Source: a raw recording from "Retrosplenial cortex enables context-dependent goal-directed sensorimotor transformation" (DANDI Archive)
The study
Thirsty head-fixed mice learn to lick for water within 1 s of a 3 ms single-whisker deflection, but only during one of two background noises, alternating every 20 trials; licking after a 10 ms tone is always rewarded. The authors ask how context changes cortical activity flow from sensation to movement.

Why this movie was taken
One of many widefield recordings, it is a calcium-insensitive control (awake mouse PB192; marker GFP, line inferred). Brightness changes reflect blood, movement or stray light, not calcium. One panel shows left dorsal cortex through the skull; no single cells resolved. Anterior right, lateral up, midline at the bottom; the top right corner is outside the brain and can flicker. Grey is dF/F minus each pixel's 25th percentile, -3.2% (black) to +5.9% (white), without haemodynamic, motion or bleaching correction. Pixels 27.8 µm, enlarged 2x; 15 raw frames averaged per frame (about 0.15 s), lightly smoothed; 0 to 29.85 s excerpt. Brown noise (whisker rewarded). Whisker deflections at 2.9 and 22.4 s (first licks ~3.6 and ~23.0 s), tone at 10.8 s (lick ~11.4 s), all with water; other movements are unlisted. Approximate atlas positions (x, y, %): whisker S1 (36,42), auditory (26,18), tongue/jaw M1 (74,52), whisker M1/M2 (70,81), retrosplenial (43,90).

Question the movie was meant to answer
Without a calcium indicator, does brightness change around stimuli and licking, and if so where and when?

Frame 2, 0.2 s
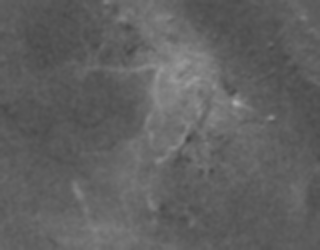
This is the left dorsal cortex of an awake mouse, seen through the skull, with sensory areas behind, motor areas in front and retrosplenial cortex along the midline. The cells carry GFP, which does not report calcium, so spiking cannot brighten it directly. Haemoglobin in the overlying vessels absorbs both the excitation light and the emitted fluorescence. In other work, active cortex dilates its arterioles over roughly a second, and the added blood dims the tissue; constriction or blood leaving brightens it. Licking and body movement add arousal-linked vascular changes and brain shifts. A whisker deflection, rewarded in this brown-noise context, will test whether such signals follow stimulus and lick without any calcium sensor.

No listed stimulus has yet arrived, but the blood supply is already uneven. Whisker S1 and auditory cortex sit near their low baseline, while a strip in front of whisker S1, reaching laterally, is about 1% brighter, probably because it holds slightly less blood. Branching surface vessels stand out as bright lines, consistent with reduced calibre or blood content. Where a bright line is flanked by a dark edge, as on the branch running toward the midline, a small brain displacement is equally likely. One frame cannot separate these.

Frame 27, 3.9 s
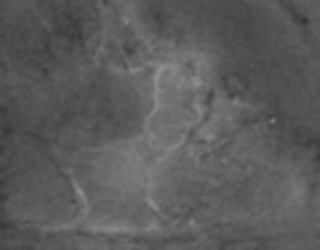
The mouse most likely moves within 0.3 s of the whisker deflection and shifts the image slightly, while whisker S1 gives no focal response. Before the stimulus, from 0.8 to 2.7 s, frontolateral tissue was bright and the posterior branch running toward the midline was dark. By 3.2 s, about 0.25 s after the deflection and 0.45 s before the listed first lick, the frontal patch had lost most of its extra brightness; by 3.3 s that branch had turned bright and other vessels had gained sharp edges. At 3.9 s, after licking began, a paired bright and dark line also ran along the midline.

Edges beyond the brain's margin sharpen together with the vessels, so the head and skull may have moved as a whole; a shift of the brain alone is not required, and the frontal patch could include stray light. The branch may be displaced or already losing blood: in other work, large veins draining to the sagittal sinus lose haemoglobin at locomotion onset, before arteries fill (PMC11931294). An unlisted movement preparing the lick is a plausible cause. Whisker S1 was already dimming by 2.7 s, so its low level is not evoked. The first frame shared this bright-branch, dark-frontal pattern, perhaps from a similar posture.

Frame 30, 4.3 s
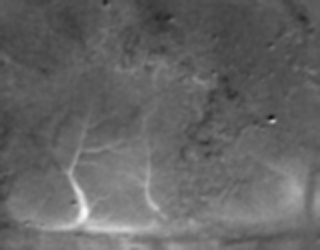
About 0.5 to 0.7 s after the first lick, the posterior vessel branches running to the midline brighten steadily, probably because they hold less blood. From 4.1 to 4.3 s the trunk and its fine tributaries brighten across their full width, most strongly where the trunk meets the midline. A second vessel running toward the midline follows, while the vessel in front of whisker S1 fades. Their convergence suggests veins draining into the sagittal sinus. In other work, such draining veins lose haemoglobin within moments of locomotion onset, perhaps compressed by rising intracranial pressure (PMC11931294); licking and the movements around it may do the same here, though pressure is not measured.

The head or brain also shifts: a frontal speck splits into a dark and a bright half by 4.1 s, then stays nearly constant while the vessels keep brightening. Displacement therefore cannot account for the whole venous change.

Frontomedial cortex near the anterior edge also brightens, by blood loss or movement. Whisker S1 shows no focal dimming 1.4 s after the deflection.

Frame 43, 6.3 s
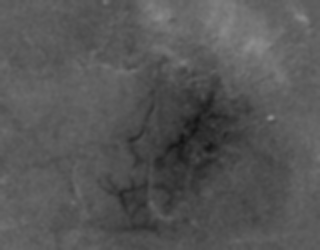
Arterioles are probably dilating in the sensorimotor cortex between whisker S1 and tongue/jaw M1, and the added blood absorbs the GFP light. From about 4.7 s, 1.1 s after the first lick, this tissue dims and a dark branching tree sharpens within it. By 5.4 to 5.7 s the darkening extends along finer branches toward the midline, some crossing a bright vein, as arteries would. The delay and branching fit functional hyperaemia from licking or other movement, though arousal could contribute. Whisker S1 itself still lacks a focal dimming; dark branches only skirt its front and medial side.

The bright veins are at their peak from 4.8 to 5.4 s, apart from a brief dip at 5.1 s, then drop sharply by 5.7 s and are nearly gone by 6.3 s. The frontal speck's paired edges relax at 5.7 s as well, linking venous emptying more closely to movement, perhaps through pressure inside the skull. The arterial tree outlasts this, so displacement alone cannot explain it. Frontolateral cortex brightens at 6.3 s, by blood loss or stray light.

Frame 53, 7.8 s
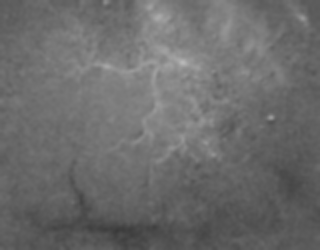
The arterioles dilate further, then narrow back toward their resting calibre, their lateral trunks first. By 6.6 to 6.8 s the dark tree and surrounding haze spread over the front and medial edge of whisker S1 and toward the midline. By 7.0 s the lateral trunks are clearing or turning bright while medial branches stay dark, as expected if tone returns from the lateral, upstream side (probably middle cerebral artery branches). By 7.8 s the lateral trunk and the branch in front of whisker S1 are bright again, as before the deflection; the midline-side tree has only faded. No branch stands out more brightly than it did before the trial, so this looks like recovery rather than constriction beyond rest.

Veins vary separately: the posterior vein brightens at 6.6 s, fades, then is dark with the midline sinus at 7.8 s. In a closed skull, shrinking arteries could leave room for veins to refill, though an unlisted movement could drive both. Sharp paired edges at 6.5 to 6.6 s, opposite in direction to those during licking, suggest another shift; they are gone by 6.8 s while the vein stays bright, so venous emptying and displacement are not locked together. Whisker S1 brightens only as part of a broad change, with no stimulus listed.

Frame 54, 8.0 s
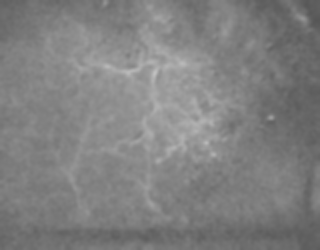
Brightness rises across the whole dorsal cortex within about 0.15 s, too fast for vessel tone, and the veins flip with it. Whisker S1 gains about 0.6% and tongue/jaw M1 0.8%, but retrosplenial and medial motor cortex gain 1.3 to 1.6%, so the change is strongest near the midline. There the posterior vein turns from dark to faintly bright along its length, fine tributaries reappear and a second vein running to the midline brightens, only slightly more than the tissue around them. The pattern of the arterial tree in front of whisker S1 hardly changes. This weakens my suggestion that veins refill into space left by shrinking arteries. A passive pressure change that drains veins and medial tissue together, from an unlisted movement or a breath, is plausible; a change in light reaching the cortex could add to it.

The frontal speck keeps its shape, arguing against a large sideways shift, although a new paired edge near the anterior midline suggests some local movement. The sinus region stays relatively dark but more diffuse, so it may not have drained with its tributaries. Whisker S1 shows no focal change, and no stimulus is listed.

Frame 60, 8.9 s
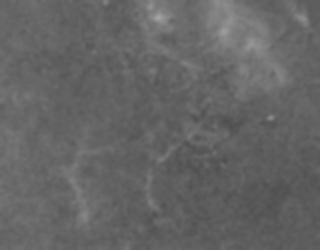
The broad brightening subsides and blood returns across most of the dorsal cortex. From 8.1 to 8.9 s the bright tree in front of whisker S1 fades and whisker S1 itself dims by about 1.5% with its surroundings. The main trunk turns dark by 8.4 s, and part of a medial branch follows by 8.6 s, before both blend into the background, consistent with arteriolar tone relaxing from the lateral, upstream side again. Slight displacement could contribute to their one-sided edges. No stimulus is listed, so this looks like a slow vascular swing.

The veins vary faster: the posterior vein and the second midline-directed vein fade by 8.6 s, then brighten by 8.9 s, probably from pressure changes with breathing or movement. The oblique branch, which darkened with the arteries after licking, keeps its brightness instead of following these venous swings, so it is probably an arteriole still near resting tone while the lateral trunk relaxes.

Frontolateral cortex brightens further around 8.2 to 8.4 s while the rest dims, suggesting movement or stray light more than local vasoconstriction.

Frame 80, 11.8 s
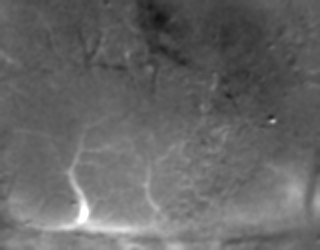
The tone trial repeats the whisker trial's sequence, so these signals more likely follow movement than a particular sense. By 11.1 s, about 0.3 s after the tone and 0.3 s before the listed lick, frontolateral cortex has lost its brightness and lateral vessels and the frontal speck gain sharp edges; by 11.4 s the patch is dark. By 11.8 s the posterior vein, second vein and adjoining midline sinus region brighten strongly, while paired edges return at the speck and midline. Displacement plus venous emptying fits. In other work, veins draining to the sagittal sinus lose haemoglobin at locomotion onset, possibly squeezed by rising intracranial pressure (PMC11931294), and most dural vessels constrict during running (PMC4181491); a similar pulse could act here. Auditory cortex shows vessel edges but no focal response.

Before the tone, arterioles medial to and in front of whisker S1 probably finished returning to resting calibre: fine branches brighten from 9.3 to 10.8 s, the oblique branch reaching about the level it had before the first trial, while the posterior vein turns dark. The oblique branch then fades as the veins brighten, behaving as an arteriole rather than a vein.

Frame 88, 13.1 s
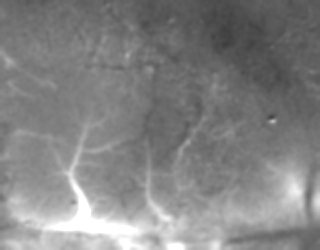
Arterioles in sensorimotor cortex probably dilate again, about 0.9 s after the first lick. A dark patch appears between whisker S1 and tongue/jaw M1 at 12.3 s, sharpens into dark branches by 12.4 to 12.6 s, then partly clears by 13.1 s. Its position and delay resemble those of the whisker trial, favouring licking, associated movement or arousal over a particular sense. Whisker S1 and auditory cortex show no focal dimming. The earlier oblique branch fades into the patch, consistent with arterial refilling.

The posterior vein and sinus region brighten sharply by 12.0 s, hold roughly steady, dip at 12.9 s and are brightest at 13.1 s. The frontal speck's paired edges have weakened by then, so displacement alone does not explain this probable venous emptying. A different oblique vessel, farther forward, emerges bright beside a dark branch and strengthens to 13.1 s: perhaps a vein beside an arteriole, although a shifted edge or early constriction remains possible. Posterolateral vessels also brighten at 13.1 s, perhaps losing blood.

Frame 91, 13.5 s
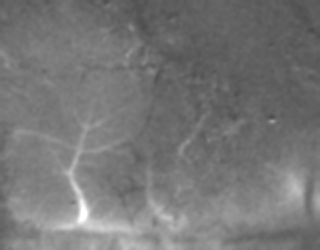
The veins are probably refilling, first and most strongly where they meet the sagittal sinus. The midline sinus region is shrinking in brightness by 13.3 s and falls steeply by 13.5 s, while the posterior vein's trunk stays bright and its fine tributaries barely change. The second vein fades too. This drop comes about 2.1 s after the first lick, as in the whisker trial, which fits release of a movement-related pressure. Blood backing up from the sinus is possible, though flow direction cannot be seen.

A brief shift of head or brain probably accompanies the change: vessel and speck edges sharpen as the cortex dims at 13.3 s, then relax by 13.5 s. Fine dark branches between the two veins outlast it, so arterioles there probably dilate while the more lateral dark patch becomes diffuse. Whisker S1 remains slightly brighter than cortex in front, with dark vessels only along its edges. The forward oblique vessel fades modestly in the same step, too little to say whether it is a vein or an arteriole.

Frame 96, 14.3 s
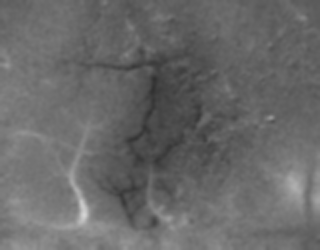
Arterioles over sensorimotor cortex probably dilate in a second wave, about 2.6 to 2.9 s after the first lick, stronger than the first along the front of whisker S1 and toward the midline. From 14.0 s, faint branches darken quickly: the lateral trunk, the branch along the front edge of whisker S1, and a separate tree with its stem toward the midline. By 14.3 s the tissue between them is darker too. The oblique arteriole, which led the first wave, is no darker now than then, so the dilation's centre has probably moved. In the whisker trial, too, the oblique branch was sharpest about 2 s after licking and the medial tree later, favouring a shared movement or arousal drive. The lateral and midline trees, probably middle and anterior cerebral artery territories, darken together here. Whisker S1 stays lighter than the cortex in front, with no focal dimming.

The veins first brighten again to 13.8 s, so the refilling I described was only a brief dip; the sinus region and posterior tributaries then fade as the arterioles fill. The forward oblique vessel fades while the posterior vein brightens, as if not governed by the midline veins. Changed edges at the frontal speck suggest slight displacement, which cannot explain the whole tree.

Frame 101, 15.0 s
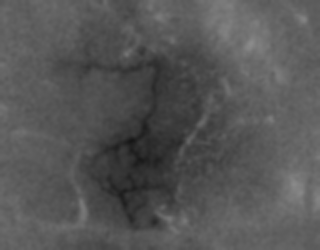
Arteriolar filling now spreads medially, 2.9 to 3.6 s after the first lick. From 14.6 s the branch along the front of whisker S1 extends a dark limb around its medial edge toward the posterior vein, and the trees from the lateral and midline sides nearly meet. By 15.0 s the lateral trunk is more diffuse while medial branches are still sharp, so the dilation I described as simultaneous did develop a late medial emphasis. Whisker S1 dims with its surroundings but stays lighter than cortex in front, so this is not a focal response.

The posterior vein, its tributaries and the second vein fade steadily, probably as arterial inflow or easing pressure refills them. The forward oblique vessel brightens meanwhile, beside a dark branch that fades: it follows neither the midline veins nor the dilating arterioles, and may be an arteriole starting to constrict or a vein with its own drainage. Frontolateral cortex brightens gradually from 14.6 s, near the corresponding stage of the whisker trial, by blood loss or stray light.

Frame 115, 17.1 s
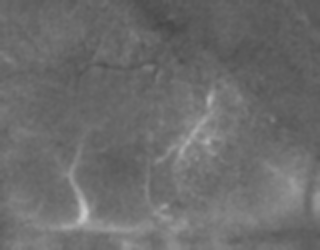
The arterioles dilated after the tone lick now narrow, while blood lingers in the tissue they supply. Between 15.0 and 15.8 s the dark trees beside whisker S1 vanish, but a diffuse dark patch between the posterior vein and the second vein lasts until about 16.4 s and has largely cleared by 16.8 s. That order suggests arterial tone recovers before the capillaries empty. The oblique arteriole turns bright again as it narrows, and together with the forward oblique vessel, bright along its length, it forms a fork; the forward vessel brightens while the posterior vein fades.

By 17.1 s the posterior vein and sinus brighten abruptly, and the second vein turns from dark to bright. Frontolateral cortex darkens and frontomedial cortex brightens, as after both stimuli, but the frontal speck lacks clear paired edges, so venous emptying occurs with little sideways shift. No stimulus or lick onset is listed here, so an unlisted movement probably suffices to cause this pattern. A smaller venous brightening at 15.3 s, gone by 15.8 s, shows that the fading I described as steady was interrupted. Whisker S1 shows no focal change.

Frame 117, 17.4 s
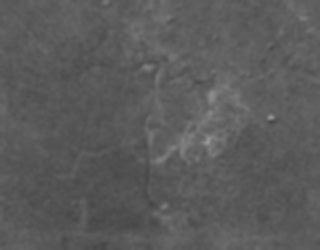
The veins refill within about 0.3 s, probably because an unlisted movement ends and its pressure is released. The posterior vein and sinus dim by 17.2 s, then lose nearly all their brightness by 17.4 s; the second vein's medial stretch turns dark. The frontomedial brightening disappears in the same step, frontolateral cortex starts to recover, and the frontal speck gains a dark edge, so the head or brain also shifts, after the venous emptying rather than with it. Arteriolar tone could hardly change this fast.

The forward oblique vessel's straight segment largely vanishes, but the neighbouring oblique arteriole and a mesh of fine bright branches persist, probably arterioles at or near resting calibre. The two prongs of the fork therefore belong to different vessels: the straight segment may be a vein, a vessel on its own schedule or a shifted edge. Whisker S1 dims only with surrounding posterior cortex.

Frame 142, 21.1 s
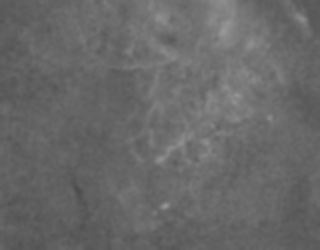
The mouse receives no listed stimulus in this interval, and its sensorimotor arterioles probably stay near resting calibre. The oblique arteriole stays bright for over 3 s, little changed at 21.1 s, while its surrounding mesh fluctuates. The straight forward segment reappears weakly from 18.0 s, is clearest near 18.8 s and is gone by 21.1 s, following neither the arteriole nor the posterior vein.

The posterior vein fluctuates: faintly dark at 18.0 s, blended in by 19.2 s, then briefly bright at 20.1 s as frontolateral cortex dims, and darkest at 20.4 s, before partly recovering by 21.1 s. This small emptying and refilling, within 0.3 s, resembles the earlier movement-linked ones. The second vein is dark only intermittently.

Frontolateral cortex brightens within 0.6 s and, apart from the dip at 20.1 to 20.4 s, stays bright. Similar brightness preceded both earlier stimuli, so it may mark a resting head or brain position, with stray light possible; speck and vessel edges sharpen at 18.9 s and relax by 19.2 s, a shift with little venous change. Branches around whisker S1's front edge brighten from 20.6 s, suggesting slightly less blood or displacement, without a focal S1 change.

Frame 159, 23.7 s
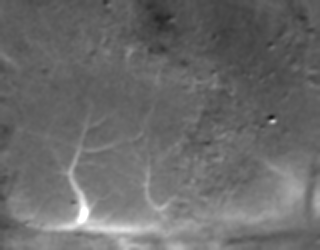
The second whisker trial repeats the first: the mouse shifts before licking, then the veins empty. Before the deflection, both midline-directed veins deepen as the branches at the front of whisker S1 stay bright, so veins are probably full and arterioles near rest. Nothing changes abruptly at 22.5 s. In the next frame, about 0.25 s after the deflection and before the first lick, frontolateral cortex loses its brightness and the frontal speck and lateral vessels gain sharp edges; by 22.8 s the patch is dark and the posterior vein has lost its dark core. An unlisted preparatory movement fits best; whisker S1 shows no focal change.

The sinus and posterior vein brighten slightly around 23.0 s, then both veins and tributaries brighten strongly from 23.4 to 23.7 s as the speck's paired edges return, now reversed in direction. The preparatory shift brought little venous brightening and the licking one much, so direction or effort may matter; displacement alone does not set venous filling. The bright arterioles meanwhile fade, probably beginning to refill, though displacement could contribute. One venous tributary follows the limb along whisker S1's medial edge that I called arterial, so that limb may be partly venous or overlie a vein.

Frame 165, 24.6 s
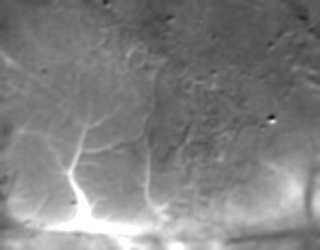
Arterioles in sensorimotor cortex probably begin dilating again, about 1 s after the first lick. A diffuse dark patch forms in front of whisker S1 by 24.0 s, and by 24.4 to 24.6 s dark branches sharpen within it. One follows the oblique branch that was bright before the trial, supporting arterial refilling. Similar timing and position in all three trials favour licking, movement or arousal as the driver. Whisker S1 brightens slightly with posterior cortex and shows no focal dimming.

The veins empty in pulses: the posterior vein and sinus brighten to 24.1 s, dip until 24.4 s, then reach their strongest brightness at 24.6 s. Frontomedial cortex and the frontal speck's edges broadly follow, suggesting repeated movement-related pressure or breathing, although frame averaging could hide a faster rhythm. At whisker S1's front and medial edge, a dark branch now runs beside the bright venous tributary, so an arteriole and vein probably lie together there; displacement may exaggerate the pair.

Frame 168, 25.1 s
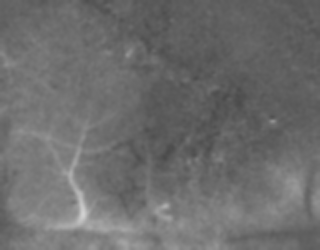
The veins are probably refilling as movement-related pressure eases, again about 2.1 s after the first lick, as in both earlier trials. The midline sinus loses brightness first, by 24.8 s; the posterior vein's trunk holds until 24.9 s, then drops steeply by 25.1 s, while the second vein almost disappears. The frontal speck keeps its paired edges through 24.9 s and loses its dark half in that last step, as frontomedial brightness fades, so the head or brain probably settles too.

Fine dark branches emerge between the two veins as vessel edges elsewhere soften, suggesting that arterioles there are filling; the fading vein glare may also unmask them. Diffuse darkening persists in front of whisker S1, which shows no focal dimming.

The limb reaching the posterior vein is bright near the vein and dark at its anterior end. The near part has brightened and dimmed with the vein, while the anterior part darkens with the arterioles, so a venous tributary and an arteriole probably overlap or run side by side here. A second bright tributary joins the posterior vein from the opposite side, making the line look continuous.

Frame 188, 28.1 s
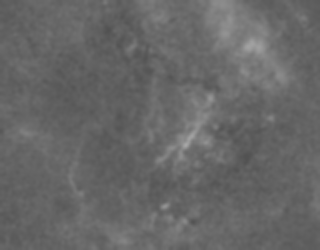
Sensorimotor arterioles dilate in a second wave, stronger medially, then narrow from the lateral side, repeating both earlier trials. The veins rebound at about 25.4 s, then fade as a sharp dark tree fills the cortex between them and in front of whisker S1 by 26.1 s, about 3 s after the first lick. By 26.6 s the lateral part has cleared, and by 27.0 s the lateral trunk and its branch along whisker S1's front are faintly bright, no more so than before the trial. Medially, a diffuse dark patch outlasts the sharp branches until about 27.6 s, probably capillary blood draining after arterial tone returns. Whisker S1 dims only at the wave's margin.

The anterior part of the limb reaching the posterior vein darkens with this tree, supporting an arteriole there beside the venous tributary. The forward oblique vessel brightens from 26.1 s, while its neighbours are dilated. By 28.1 s it and the recovering oblique arteriole form a forked line as the posterior vein nearly vanishes. The frontal speck hardly moves then, so a shifted edge is unlikely; an arteriole on its own schedule or a vein draining separately could explain it. Frontolateral brightness returns by 26.6 s, possibly as the head or brain settles.

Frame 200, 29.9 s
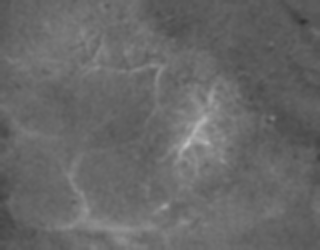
Arterioles in sensorimotor cortex probably settle back to resting calibre, while three brief venous emptyings interrupt with no listed stimulus. The forward oblique vessel stays bright throughout, and by 29.6 to 29.9 s fine side branches and a haze surround it, so the small vessels connected to it probably hold less blood too. The branch along the front of whisker S1 brightens from 28.4 s to about its level before the first trial. At 28.9 s the limb is bright around the medial edge, as an arteriole would be, but dark where it joins the posterior vein, which has faded; a tributary and an arteriole lying together would explain both. By 29.9 s a lateral branch is sharp too, though a shift may sharpen it.

The posterior vein and sinus brighten at 28.5 to 28.7 s, fade by 28.9 s, and brighten again at 29.1 and 29.9 s. Frontolateral brightness falls at all three and recovers between, fitting unlisted movements away from a resting position. Whisker S1 shows no focal response. Without a calcium sensor, brightness therefore changes around stimuli and licking, but also outside them.

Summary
The GFP here does not report calcium, so brightness most likely follows absorption by blood, plus movement. Around each rewarded response the same sequence appears. The image shifts about 0.25-0.3 s after the stimulus (3.2, 11.1 and 22.7 s), before the listed first lick in all three trials; edges outside the brain join in, so the whole head may move. During licking the shift is in the opposite direction. Veins near the midline then brighten (4.1-5.4, 11.8-13.1 and 23.7-24.6 s), probably squeezed empty by movement-related pressure, and dim in steps. Sensorimotor arterioles probably dilate from about 1 s after the first lick: the oblique arteriole in front of whisker S1 is sharpest at about 1.5-2 s, the tree nearer the midline at about 2.4-3.3 s. The branches then clear and turn bright, but no arteriole stands out more than it did before the first trial, so this is recovery rather than demonstrated constriction below rest. Other venous or medial brightenings at 8.0, 17.1, 20.1, 28.6, 29.1 and 29.9 s, with no listed stimulus, point to unlisted movements or breathing. Vessel identities and blood changes are inferred from shape and timing.

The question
Yes: without a calcium indicator, brightness changes around stimuli and licking, by several percent in places. The movie shows this clearly but answers only partly what drives it. Fast changes lie in the midline veins, vessel edges and frontal cortex (3.2-5.4, 11.1-13.1 and 22.7-24.6 s). Slower dimming lies mainly between whisker S1 and tongue/jaw M1 and medially (6.3, 14.3 and 26.1 s). I saw no focal whisker S1 brightening within 0.3 s of either deflection, whereas S1 in a GCaMP mouse brightened by 1-2% in that time; the tone gave no focal auditory response. Small ones could be hidden in single trials. A second recording of this mouse and one of another GFP mouse show the same venous brightening followed by a dark arterial tree around rewarded licks; an unlicked no-stimulus trial in this mouse's second recording showed neither. Three trials, all licked, cannot separate sensation, licking, reward and arousal; aligned averages with misses and lick-free trials could.

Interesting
1. The forward oblique vessel is dark before the first trial, brightens while neighbouring arterioles are dark (14.6-15.0 and 26.1 s) and is sharp in a bright haze by 29.9 s. It follows neither the arterioles, the midline veins nor the image shift. It may be an arteriole on its own schedule or a separately draining vein; low confidence. Two-photon diameter and flow imaging would decide.

2. Midline veins brighten and dim within 0.15-0.3 s, with and without listed stimuli (17.1-17.4, 20.1, 25.1 s). Body movement may pump cortical venous blood, as large draining veins lose haemoglobin at locomotion onset in other work (PMC11931294); moderate confidence, because shift and light changes contribute, as in the field-wide step at 8.0 s. Abdominal EMG, breathing and body video, with image registration, would test this.

3. Dark branches clear laterally first, while a medial haze lasts longer (15.8-16.4 and 26.6-27.6 s). Arterial tone may recover before capillaries empty, starting upstream; low to moderate confidence. Two-wavelength reflectance imaging plus capillary imaging could separate these compartments.

